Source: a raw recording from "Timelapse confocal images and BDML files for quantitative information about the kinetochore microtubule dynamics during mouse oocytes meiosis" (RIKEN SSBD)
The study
The authors film live mouse oocytes in meiosis I to ask how Aurora B/C kinase and the phosphatase PP2A-B56 regulate the attachment of kinetochores to microtubules.

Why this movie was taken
It is one of several oocytes recorded in an experiment with the Aurora B/C inhibitor AZD1152. The archive labels them all as treated, but controls may be included, so this oocyte's treatment is unconfirmed; dose and time of addition are unknown. Green is mEGFP-CENP-C (kinetochores), red is H2B-mCherry (chromosomes); microtubules are not labelled. Single panel: a maximum projection of 17 confocal planes 1 µm apart, of a 30 µm field around the chromosomes, not the whole oocyte; 0.059 µm per pixel. 181 time points; interval and real times unknown. Six segments were joined, and the file order was reversed so that the movie plays forwards (inferred). The field seems to be re-centred during imaging, so sudden whole-field shifts are probably not chromosome movement, and chromosomes can leave the imaged volume. Depth is lost in projection. Bleaching is not corrected; faint speckle is noise.

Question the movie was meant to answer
How do the chromosomes and their kinetochores change in arrangement and position over the recorded part of meiosis I?

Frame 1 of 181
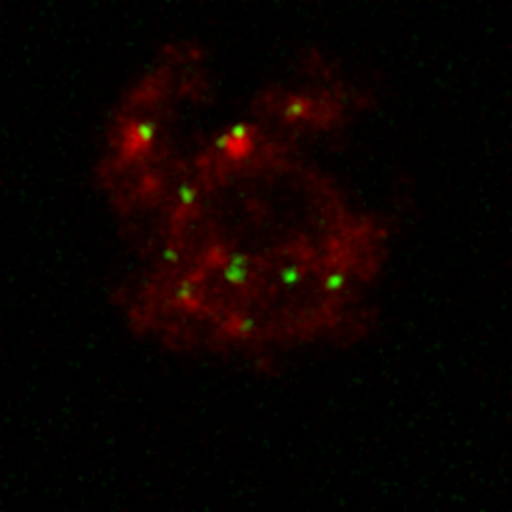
This mouse oocyte still appears to be at the germinal vesicle stage, in prophase I arrest or just leaving it, with its chromosomes not yet condensed. H2B-mCherry shows chromatin spread as faint, cloudy threads across about 17 µm, roughly the span of a nucleus, around a darker core that is probably the nucleolus. The few dense H2B patches, some touching CENP-C foci, are probably pericentromeric heterochromatin, which lies near one end of each mouse chromosome.

The oocyte should hold 20 bivalents, homologous pairs joined by crossovers and arm cohesion, with 40 sister-kinetochore pairs. Only about a dozen mEGFP-CENP-C foci are visible, uneven in size and one clearly lobed, so centromeres are probably clustered, although some may overlap in projection or lie outside the volume. CENP-C is an inner centromere-kinetochore protein, so these foci mark position, not microtubule attachment.

On resumption of meiosis, chromosomes normally condense, the nuclear envelope breaks down, and a spindle forms without centrioles. Homologous kinetochores must then attach to opposite poles: Aurora B/C destabilises incorrect attachments, while PP2A-B56 opposes it and helps stabilise them. The experiment asks how inhibiting Aurora B/C alters this, but this oocyte's treatment is unconfirmed, and nothing here yet tests attachment.

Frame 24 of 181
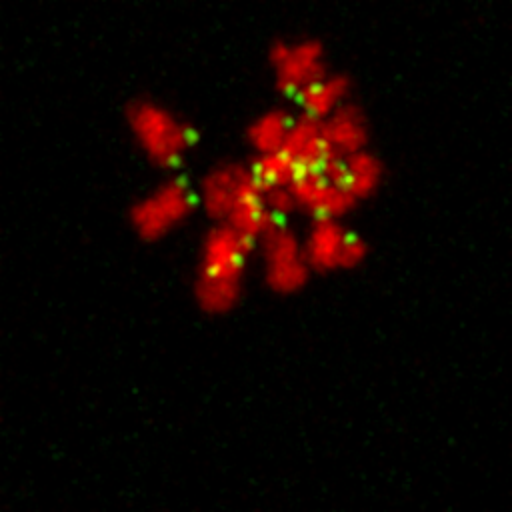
The oocyte has resumed meiosis, condensing its diffuse chromatin into separate, compact chromosomes. Little changed through frame 9. By frame 13 the H2B-mCherry threads were thickening and drawing together, and by frame 16 the dark probable nucleolus was gone. Nuclear envelope breakdown probably fell around then, though no envelope marker shows it. Condensin-driven compaction would explain the brighter, stubby rods, about 3–4 µm long and probably bivalents, that resolve by frame 24.

CENP-C foci rise from about a dozen to roughly 25–30, supporting the earlier idea that centromeres were clustered. Many kinetochores now lie toward the middle, with arms pointing outward. Two outlying chromosomes each turn what look like two foci inward from the same end, so their homologous kinetochores are probably not yet pulled toward opposite poles. In other mouse oocytes, early prometaphase chromosomes gather around a microtubule ball, which could produce this layout, but microtubules are unlabelled, so attachment remains untested.

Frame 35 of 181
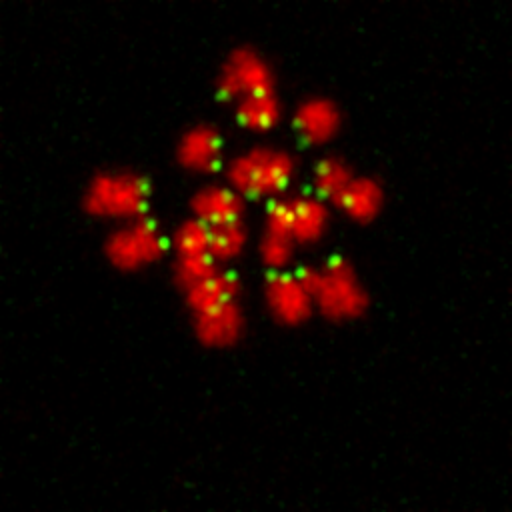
The oocyte is spreading its bivalents apart, but not yet lining them up. Between frames 24 and 35 the crowded H2B-mCherry mass gradually opens into mostly separate chromosomes, and the group widens modestly, from about 14 by 17 µm to 16 by 18 µm. Resolved CENP-C foci rise to roughly 40, the number expected for 20 bivalents, so the earlier lower count probably reflected crowding and overlap.

Outer bivalents still turn their kinetochores inward and arms outward, while those in the middle may be the near and far sides of a shell seen in projection. This fits the microtubule-ball idea: in other mouse oocytes, an apolar spherical spindle forms first and chromosomes move along its surface before they form a belt (PMC12457643).

The two left-hand bivalents keep their paired foci about 1.3–1.8 µm apart at the same end, without progressive stretching. Those homologous kinetochores are therefore probably not yet under sustained opposing pull. This stage does not reveal whether Aurora B/C was inhibited.

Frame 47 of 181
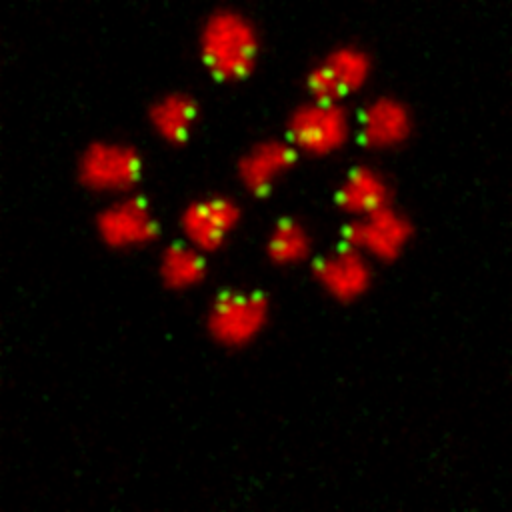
The oocyte is clearing its bivalents from the middle of the group and carrying them toward a ring, as expected when the prometaphase belt forms. Between frames 35 and 47 the central cluster gradually breaks up, several bivalents move to the rim, and the group widens from about 18 to 20 µm. Rim chromosomes still point CENP-C foci inward and H2B-labelled arms outward. This strengthens the shell idea: in other mouse oocytes, microtubules probably push arms outward while kinetochores contact the spindle surface laterally. The ring could be a belt viewed near the spindle axis, but a few bivalents remain inside it and depth is lost.

Nearly 40 foci remain, so most chromosomes are still in the volume; masses with four foci are probably overlapping bivalents. One central bivalent now shows foci at opposite ends, about 2.6 µm apart, perhaps early stretching or just rotation. The left-hand pairs remain unstretched, so sustained bipolar tension is not evident, and Aurora B/C status remains unclear.

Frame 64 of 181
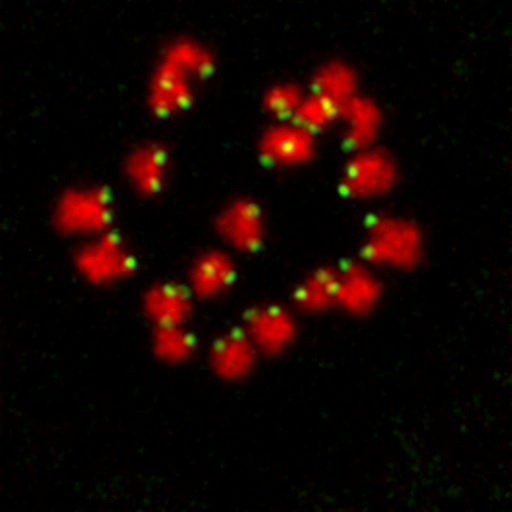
The oocyte is completing an open ring of bivalents, with chromosomes still moving outward rather than onto a metaphase plate. The four-focus mass left of centre separates by frame 53, and one of its bivalents joins the lower-left rim. Another moves from the lower-right interior to the rim by frame 64, while the bottom and top masses open into pairs. This supports the earlier overlap reading, and about 20 bivalents can now be picked out. The ring widens only modestly, to about 22 µm, and two bivalents remain inside, with a crowded group at its upper right.

Most rim kinetochores still face inward, consistent with lateral contact on a central spindle. If this is a belt seen end-on, bioriented homologous kinetochores should line up in depth; instead, many pairs lie side by side in projection, so biorientation is probably incomplete. The central bivalent's foci turn to one side and close from 2.6 to about 2 µm, favouring rotation over the early stretching suggested before. Left-hand pairs remain unstretched, and Aurora B/C status is still undetermined.

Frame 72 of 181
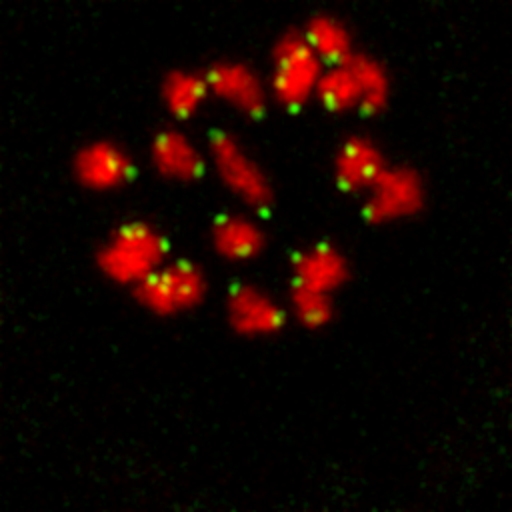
The oocyte is starting to pull homologous kinetochores apart, and its orderly ring begins to deform as bivalents reorient. The central bivalent gives the clearest evidence: its CENP-C foci separate from about 2 to 4 µm between frames 65 and 67, reaching about 5 µm by frame 72. The foci lead at both tips while its H2B-labelled chromatin becomes long, thin and continuous. Rotation may add to the increase, but this shape fits probable biorientation, with opposing pull resisted by crossovers and arm cohesion. In other mouse oocytes, spindle elongation stretches homologues, and bivalents that move to the inner part of the equator stretch before outer ones (PMC12457643), as this central one does.

At least three others, at the top, upper left and bottom, now hold foci at opposite ends, about 2.7–3.3 µm apart, on a similar axis. They probably share a spindle axis lying largely across the image, so the belt is no longer seen end-on, if it ever was. The inner bivalent that reached the bottom rim apparently returns inward by frame 71, with crowding at lower left.

The outermost left pair remains unstretched, so biorientation is uneven. Such stretching does not establish Aurora B/C status.

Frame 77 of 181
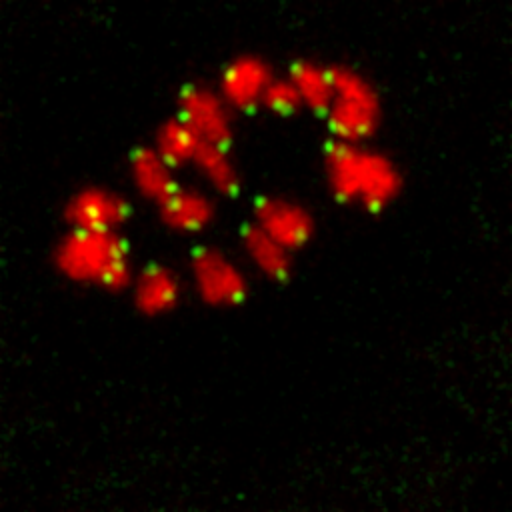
The oocyte is gathering its bivalents toward a common equator, probably the start of congression, as more homologous kinetochores come under opposing pull. The chromosome group gradually narrows along the shared kinetochore axis from about 17 to 13 µm, while staying about 20 µm long at right angles. A belt turning toward edge-on could look similar, so inward movement and rotation cannot be separated here. The ring is thus flattening into an oval around a smaller central gap.

The two lower-right bivalents support spreading biorientation: they become parallel, with CENP-C foci at opposite ends about 3.1–3.4 µm apart. The most elongated bivalent joins a row to its left and probably remains stretched at about 4–5 µm, although overlap obscures its upper focus.

The outermost left bivalent closes up against the crowded lower-left group, its foci still under 2 µm apart in projection. Alignment therefore remains uneven, and Aurora B/C status is still undetermined.

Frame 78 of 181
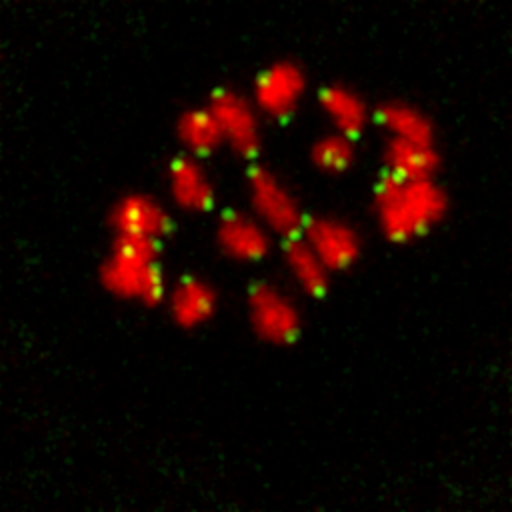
The oocyte is still rearranging its bivalents, and two move from the upper rim into the central gap. Beyond the probable re-centring shift, each travels about 2 µm relative to the group. This is the largest one-frame rearrangement since the chromosomes first separated from one another. Fast pulls could explain it; six equal recorded segments would not join here, although a longer interval cannot be excluded.

The most elongated bivalent leaves its row with CENP-C foci resolved at both tips, about 4.5 µm apart, supporting probable biorientation. A lower-left neighbour's foci open from about 1.7 to 2.9 µm, by stretch or rotation. The small bivalent from the top rim enters with foci under 1 µm apart, so it is either unstretched or seen end-on.

The group widens from about 13 to 15 µm along the shared kinetochore axis, so the narrowing I linked to congression was not steady. Tilt alone is unlikely, because most well-separated pairs keep their spacing. Uneven or changing poleward pulls probably contribute. The left-hand cluster still has closely paired foci.

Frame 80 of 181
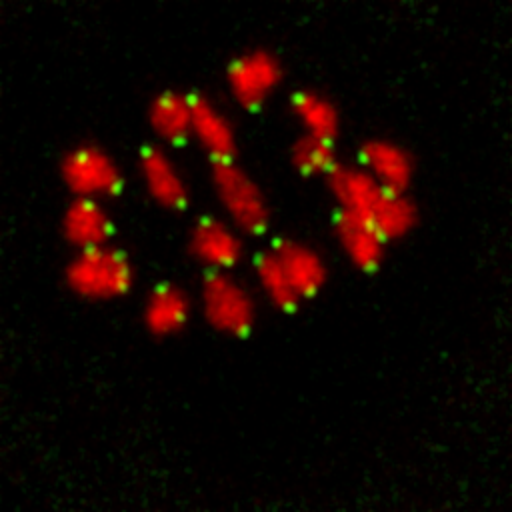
The oocyte is extending opposing pull to more bivalents, but has not yet drawn them onto a common equator. Left of centre, one bivalent's CENP-C foci separate from about 2.8 to 3.7 µm while its H2B-labelled chromatin narrows, favouring stretch between opposite poles over rotation alone. The most elongated bivalent holds near 4.5 µm, probably because poleward pull is balanced by crossovers and arm cohesion.

The left-hand cluster begins to disperse: its uppermost bivalent moves about 2.5 µm along the rim relative to its neighbour, mostly by frame 79, and its foci open from about 2.1 to 2.6 µm. Below it, two overlapping bivalents still show four foci on their inner and upper edges, with no clear stretch. The crowded right-hand group also spreads out, but remains partly overlapped.

The small central bivalent keeps its foci about 1 µm apart. The group stays about 15 µm across along the kinetochore axis and 20 µm long, so biorientation appears to be advancing without net congression. Neither feature establishes Aurora B/C status.

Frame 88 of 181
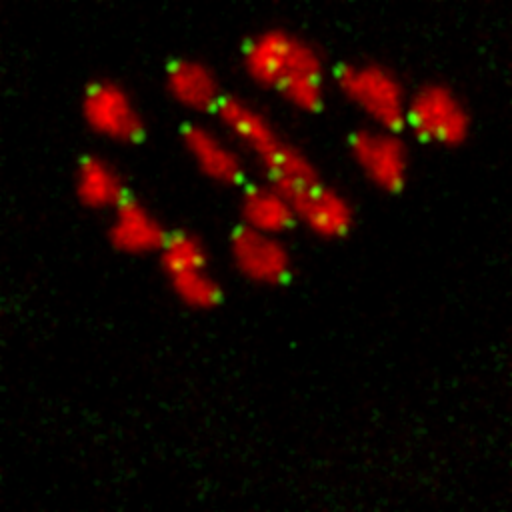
The oocyte is extending biorientation to most of its bivalents, and the left-hand laggards described earlier have now joined in. The upper two left bivalents open their CENP-C foci from about 2.7 to 3.7 µm and from 1.9 to 3.2 µm. Below them, the four-focus mass separates by frame 85 into two bivalents with foci at opposite ends. Most pairs now lie nearly parallel, so homologous kinetochores probably face opposite poles. Rotation into the image plane may add to the spacing. The shared axis also turns by roughly 10°, perhaps with the spindle.

The right-hand crowd sheds one bivalent by frame 83 and breaks up between frames 85 and 87, freeing two more with foci about 3.7 and 4.6 µm apart. Two overlapping bivalents at the far edge still cluster foci on their inner side, so they are probably not yet bioriented.

The whole group first spreads, reaching about 25 µm at its longest and 19–20 µm along the kinetochore axis at frames 84–86, with three central bivalents end to end in a chain; by frame 88 it is back to about 17 µm along that axis. Spindle elongation, which stretches homologues in other mouse oocytes (PMC12457643), could account for the spread, but microtubules are unlabelled. Biorientation is therefore running ahead of congression, and Aurora B/C status remains unclear.

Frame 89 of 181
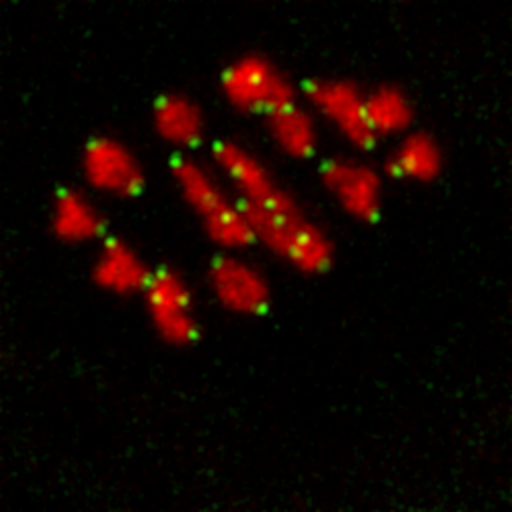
The oocyte is sliding several bivalents along the shared kinetochore axis toward the middle of the group, which fits renewed congression, though one step cannot show it is sustained. Beyond the probable re-centring shift, the outermost upper-left bivalent moves inward by about 1.3 µm. A short central bivalent slides nearly 2 µm past its end-on neighbour, so their CENP-C foci now interleave, probably at different depths. Both keep similar focus spacing (about 3–4 µm) and orientation, favouring translation under unequal poleward forces over tilting. The group narrows from about 16.5 to 15 µm along that axis, but earlier narrowing reversed.

At the far right, the two overlapping bivalents part by about 3.5 µm. Each still has closely paired foci, under 1 µm apart on its inner side, so they are probably not bioriented, although an end-on view could look similar. The top cluster also opens, exposing a bivalent with foci about 2.9 µm apart. Several moves in one frame are not exceptional here, since some recent steps rearranged the group as much, so bivalents are probably being moved briskly at this stage. Aurora B/C status remains unclear.

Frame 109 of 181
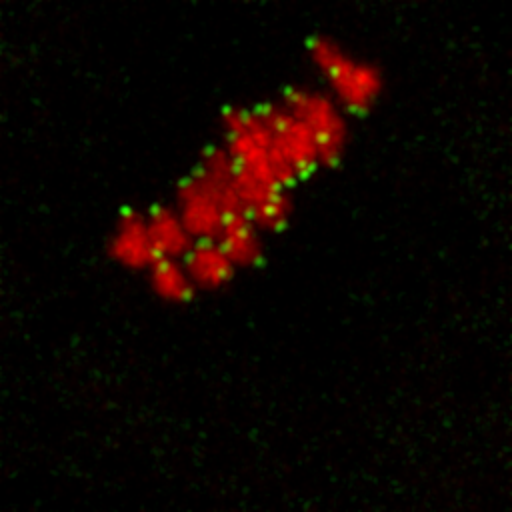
The oocyte is now congressing its bivalents into a broad, metaphase-like plate, and this time most of the gathering lasts. Along the kinetochore axis the group narrows from about 15 to 9 µm by frame 99, then fluctuates between about 9 and 13 µm as bivalents at its ends stray, while its length at right angles stays about 19–20 µm. Bivalents that lay end to end now mostly pack side by side, with many of the roughly 40 CENP-C foci lining the two faces. Opposing poleward pulls probably balance near the spindle equator, although the belt turning edge-on may also contribute.

One long, thin bivalent at the upper-right end does not settle. It lies beyond the upper face at frames 95–98, is seen toward the lower face at frames 101–105, then slides past its short neighbour at frames 106–107 and again protrudes upward by frame 108. Its foci stay at opposite tips, about 3.5–5 µm apart when both are resolved, so it probably oscillates between two attached poles, although overlap breaks the track around frame 99.

The short neighbour, a late right-hand bivalent, shows unresolved foci on one side at frame 96. They open to about 2–2.6 µm at frames 101–104, but by frames 108–110 the likely pair is only 1.5–1.8 µm apart, so its biorientation is not yet secure. Such alignment does not settle Aurora B/C status, and homologues have not separated.

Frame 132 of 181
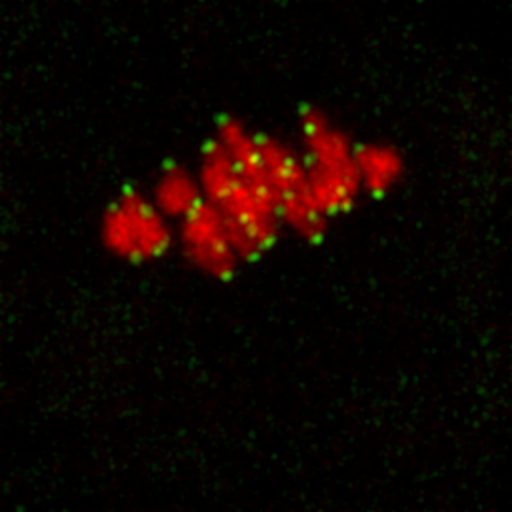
The oocyte holds its bivalents under opposing pull in a loose metaphase-like plate, without separating homologues. The group gradually turns by about 25°, while the kinetochore axis turns less, roughly 10°, the same way, so the whole spindle probably rotates or the oocyte moves.

The long, thin bivalent at the upper-right end protrudes beyond the upper face until frame 112, draws in over frames 113–115, and by frame 117 extends toward the lower face, its H2B-labelled chromatin spanning nearly 5 µm. It has thus probably swung back across the equator while stretched, as unequal poleward pulls on two attached kinetochores would do. Its short edge neighbour settles later: its likely CENP-C pair is within about 1–2 µm through frames 112–115, then opens to nearly 3 µm at frame 117 and is similar at frame 124, arms bulging outward. That supports its late biorientation.

Elsewhere alignment fluctuates: one bivalent sits outside the lower face at frames 112–113, and another protrudes around frames 123–129, when the group reaches about 12 µm across. By frame 132 it is about 9 µm, suggesting balancing rather than failing forces. Many foci now overlie the plate's interior, through staggering or tilt in depth, so its two faces are less orderly than before. Aurora B/C status remains unclear.

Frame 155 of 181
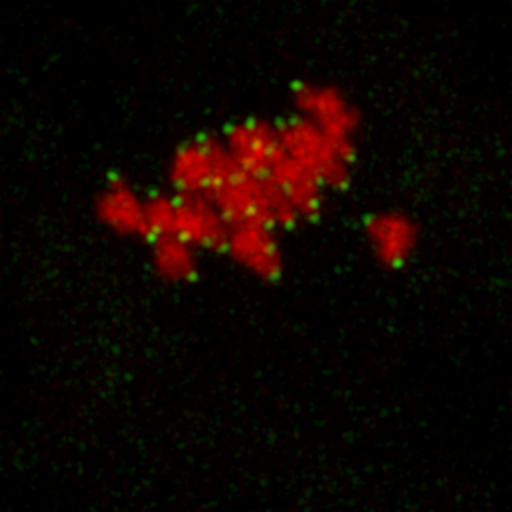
The oocyte is losing alignment without separating homologues: it returns some strays to the plate, while one bivalent leaves the equator and is still off it at frame 155. At frame 143 this bivalent, probably the short right-hand edge one, lies toward the lower spindle face. By frame 144 a clear gap separates it from the plate, and at frame 155 it sits about 6–7 µm off the plate's midline, near one end of the plate.

Its CENP-C foci stay about 3 µm apart at opposite ends throughout, so it probably keeps attachments to both poles but is drawn by unequal force. A wrong attachment on one side could look the same.

Several left-hand bivalents also spread apart. Two stand 5–6 µm off the midline, beyond the upper face, at frames 139–142, their foci about 2.3 and 3.2 µm apart; one slips back toward the end of the plate by frame 144, and the other stays out until about frame 151, then probably rejoins. The remaining plate is still roughly 10 µm deep, so the balanced forces suggested at frame 132 do not hold for every bivalent. Inhibiting Aurora C can make chromosomes oscillate in and out of alignment in other mouse oocytes (PMC3937256), but strays that return do not establish treatment here.

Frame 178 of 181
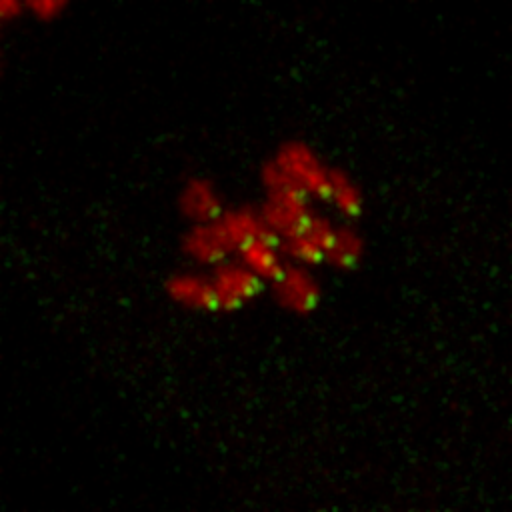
The oocyte has entered anaphase I, and its homologues part abruptly between frames 174 and 175. Beforehand, the lower stray nears the plate at frame 159 and merges with it by frame 163. The bivalents form a tighter plate, about 7–8 µm deep at frames 164–169, which also turns by about 40° from its frame 155 orientation. Alignment is not complete: from frame 170 another bivalent stands off the upper-left face, and it is still there at frame 174, its foci nearly 4 µm apart, as the group broadens.

At frame 175 two sets face away from each other with CENP-C foci leading and arms trailing, as poleward pull would produce. The mean positions of their kinetochores are about 11 µm apart, then 18 µm at frame 176 and 21 µm at frame 177. Each set shows about 20 foci and nearly equal H2B signal, which fits an even split of 20 homologues with sister kinetochores still paired, though overlap prevents an exact count. One chromosome trails its set at frames 176–177; it may be the homologue released from the off-plate bivalent. At frame 178 the view has probably been re-centred on one set, leaving its partner almost out of the field.

APC/C-activated separase probably cleaved arm cohesin, releasing the crossovers, while PP2A, recruited by shugoshin, protected centromeric cohesin. Polar-body formation cannot be seen. Anaphase alone does not reveal Aurora B/C status.

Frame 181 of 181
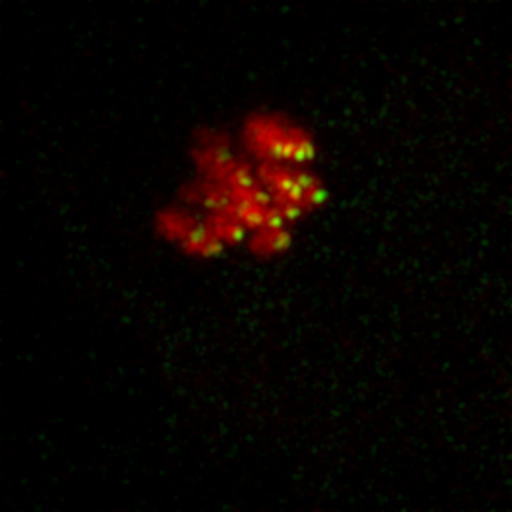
The oocyte is carrying its separated homologues further apart and gathering the visible set into a tighter group, as expected in later anaphase I. Between frames 178 and 179 the visible set shifts away from its partner while the partner almost leaves the field. Re-centring alone would move both the same way, so segregation is probably continuing. The set's later shift in the opposite direction, from frame 179 to 180, is probably re-centring or whole-spindle movement.

The H2B-labelled set shrinks from about 11.5 by 10 µm to 10 by 8.7 µm, and gaps between chromosomes partly close. Converging microtubules probably draw the kinetochores together near the pole, although tilt could contribute. Four CENP-C foci line up within about 2 µm at upper right, with arms still trailing.

About 20 foci remain, consistent with sister kinetochores staying paired, but overlap rules out an exact count. The movie ends before polar-body formation can be judged, and treatment remains unconfirmed.

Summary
The mouse oocyte resumes meiosis I and separates its homologues by first spreading its bivalents, then biorienting and aligning them. At frame 1, chromatin is diffuse and CENP-C foci are few, probably because centromeres are clustered. Chromosomes condense over frames 13–24. By frame 64 they form an open ring about 22 µm wide, with most kinetochores facing inward, probably around a microtubule mass. From frames 65–72, homologous kinetochores begin to part on a shared axis, a central bivalent first, and most pairs are probably bioriented by frame 88. Opposing poleward pull, resisted by crossovers and arm cohesion, would explain the stretched bivalents. The group narrows into a loose plate by frames 99–109, but single bivalents keep leaving and rejoining it, including one stray at frames 144–160. The plate tightens around frames 164–169, and homologues part between frames 174 and 175, when separase has probably cleaved arm cohesin. Kinetochores of the two sets are about 21 µm apart by frame 177, each set with about 20 foci, consistent with sister kinetochores staying paired. By frame 181 the set still in view is tighter. Real times are unknown.

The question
This movie answers the question well for arrangement, less for mechanism. It clearly shows the order: diffuse chromatin (frame 1), a ring with inward kinetochores (64), pairs stretched along a common axis (80–88), a loose plate with many kinetochores on two faces (109), and separated homologues with kinetochores leading (175–181). Foci open from under 2 µm to about 3–5 µm, so biorientation is probable, but rotation and lost depth limit distances. Attachment is inferred because microtubules are unlabelled. Rates cannot be given. Both sets are in view at frames 175–176, with about 20 foci each and similar H2B signal, so segregation looks even, though overlap prevents an exact count. Treatment is unconfirmed. Two other oocytes of the series follow the same course to anaphase. A third scatters its bivalents without a belt, draws its chromatin into a long bundle, and collapses back into one mass without clean separation. High doses of AZD1152 give misaligned chromosomes and failed division in other work (PMC3937256), so this oocyte looks more like a control, but that is a guess from resemblance.

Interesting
1. Bivalents stretch before they congress: at frames 80–88 many pairs are 3–4.6 µm apart, yet the group is 15–20 µm deep along their axis. In other mouse oocytes, spindle elongation stretches homologues, inner ones first, and stretched bivalents then align (PMC12457643), and the two similar oocytes here also stretch before a compact plate. I am fairly confident of the order, less of why the group widens at frames 84–86. Label microtubules and poles, and track pairs in 3D.

2. Bivalents keep crossing or leaving the plate while stretched. A long, thin one probably swings from one face to the other and back (frames 101–117); another drifts 6–7 µm off with its foci still about 3 µm apart, then seems to rejoin. They may keep attachments to both poles under unequal pull, or carry a faulty one that is corrected. Confidence is moderate, because overlap breaks the tracks. Track them in 3D, image cold-stable fibres in fixed oocytes with similar strays, and compare confirmed controls with AZD1152.

3. Anaphase begins with one bivalent still off the plate (frames 170–174), and one chromosome then trails its set (176–177). If they are homologues, the trailing one simply had further to travel, and the checkpoint tolerated misalignment. Confidence is low, because the link between them is not tracked. Film the 174–177 step at shorter intervals in 3D, with a checkpoint protein such as Mad2 labelled.

